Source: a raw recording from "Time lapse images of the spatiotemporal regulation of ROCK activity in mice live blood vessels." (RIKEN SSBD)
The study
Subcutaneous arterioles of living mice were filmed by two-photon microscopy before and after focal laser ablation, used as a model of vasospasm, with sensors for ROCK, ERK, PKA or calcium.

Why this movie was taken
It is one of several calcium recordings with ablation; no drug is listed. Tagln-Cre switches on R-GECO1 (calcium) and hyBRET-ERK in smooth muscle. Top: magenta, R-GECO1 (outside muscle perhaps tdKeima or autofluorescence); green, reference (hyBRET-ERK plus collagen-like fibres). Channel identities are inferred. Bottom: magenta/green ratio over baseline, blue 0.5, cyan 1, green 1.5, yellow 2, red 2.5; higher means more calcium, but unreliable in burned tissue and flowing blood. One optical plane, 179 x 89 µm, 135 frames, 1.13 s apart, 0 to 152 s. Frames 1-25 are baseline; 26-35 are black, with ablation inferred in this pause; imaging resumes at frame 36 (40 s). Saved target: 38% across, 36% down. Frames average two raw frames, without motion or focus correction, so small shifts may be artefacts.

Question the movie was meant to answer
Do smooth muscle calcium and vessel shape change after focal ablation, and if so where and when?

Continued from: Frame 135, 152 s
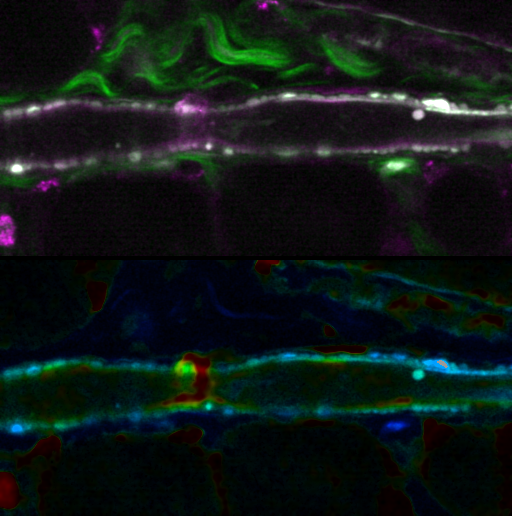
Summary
Circular smooth muscle sets an arteriole's calibre. In other work, calcium-calmodulin activates myosin light-chain kinase to narrow the vessel, and myosin phosphatase, which ROCK restrains, relaxes it.

From 0 to 27 s the muscle was quiet and the lumen open, about 16-20 µm wide between target and taper and up to 25 µm opposite; it narrowed by about 8% before the plane drifted. By 40 s, after the unfilmed ablation, R-GECO1 ratio had risen to about 1.5 along the whole visible wall, and to about 2 facing the target. The vessel had narrowed by about 35-45%. Torn membranes probably admitted calcium, and coupling or released ATP could have recruited neighbours.

Calcium outside the burn halved its rise by about 54-61 s, while narrowing lasted to about 70 s and the wall shortened lengthwise. At 71-73 s the stretch opposite the taper opened abruptly, though collagen beside it kept its outlines. The flanks then widened slowly to 152 s, apart from a dip of 1-2.5 µm beside the burn at 88-101 s. Most muscle returned near a ratio of 1; the burned ring stayed about 13 µm wide.

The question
Largely answered. Smooth muscle calcium and vessel shape both change after ablation. The 0 and 27 s frames show the quiet, open vessel; at 40 and 50 s high calcium and narrowing extend at least 60 µm one way, to the edge of view, and 90 µm the other. At 88 s calcium outside the burn is still 10-20% above baseline and is near it by about 125 s. At 152 s the taper side has recovered, the opposite side is 10-15% narrower than before, and a waist remains at the burn, where the ratio has eased only from about 2 to 1.6. Three sibling recordings show the same spread, constriction and later reopening.

The movie does not show onset, spread or whether calcium rose before constriction, because these fell in the imaging gap. One plane, probably off the midline, can exaggerate the speed of reopening. Ratios at the burn and in the lumen are unreliable, and no unablated control is shown.

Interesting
1. Constriction outlasts the calcium fall by roughly 15 s: calcium is half recovered by about 54-61 s, width by about 72-78 s, and no calcium step marks the sudden opening. Myosin may stay phosphorylated, perhaps through ROCK; in rat tail artery, sustained contraction after depolarisation depends on RhoA (PMC11959149). A closing threshold, at which tension exceeds pressure (PMC12941644), could make reopening abrupt. Fairly sure of the order, unsure of the cause. Test: fast volumetric calcium and diameter imaging with plasma dye, ROCK sensors and a ROCK inhibitor.

2. The wall shortens lengthwise toward the burn (50-61 s), then recoils (66-88 s); adjoining collagen is dragged along by less. Oblique muscle contraction or released tension could do this. Fairly sure of the motion, unsure of the cause. Test: track wall landmarks in 3D, with myosin blocked or the vessel relaxed beforehand.

3. Signal without matching reference fills the narrowed lumen (50 and 66 s), clears beside the burn as that stretch opens (73 s), then remains mainly across the burned ring. Late wisps flicker just past the ring (145 and 152 s). These might be slowed blood, then a small platelet clump. Low confidence, since burn products or wall signal could look alike. Test: label platelets and plasma, and apply a vasodilator to see whether the ring opens.

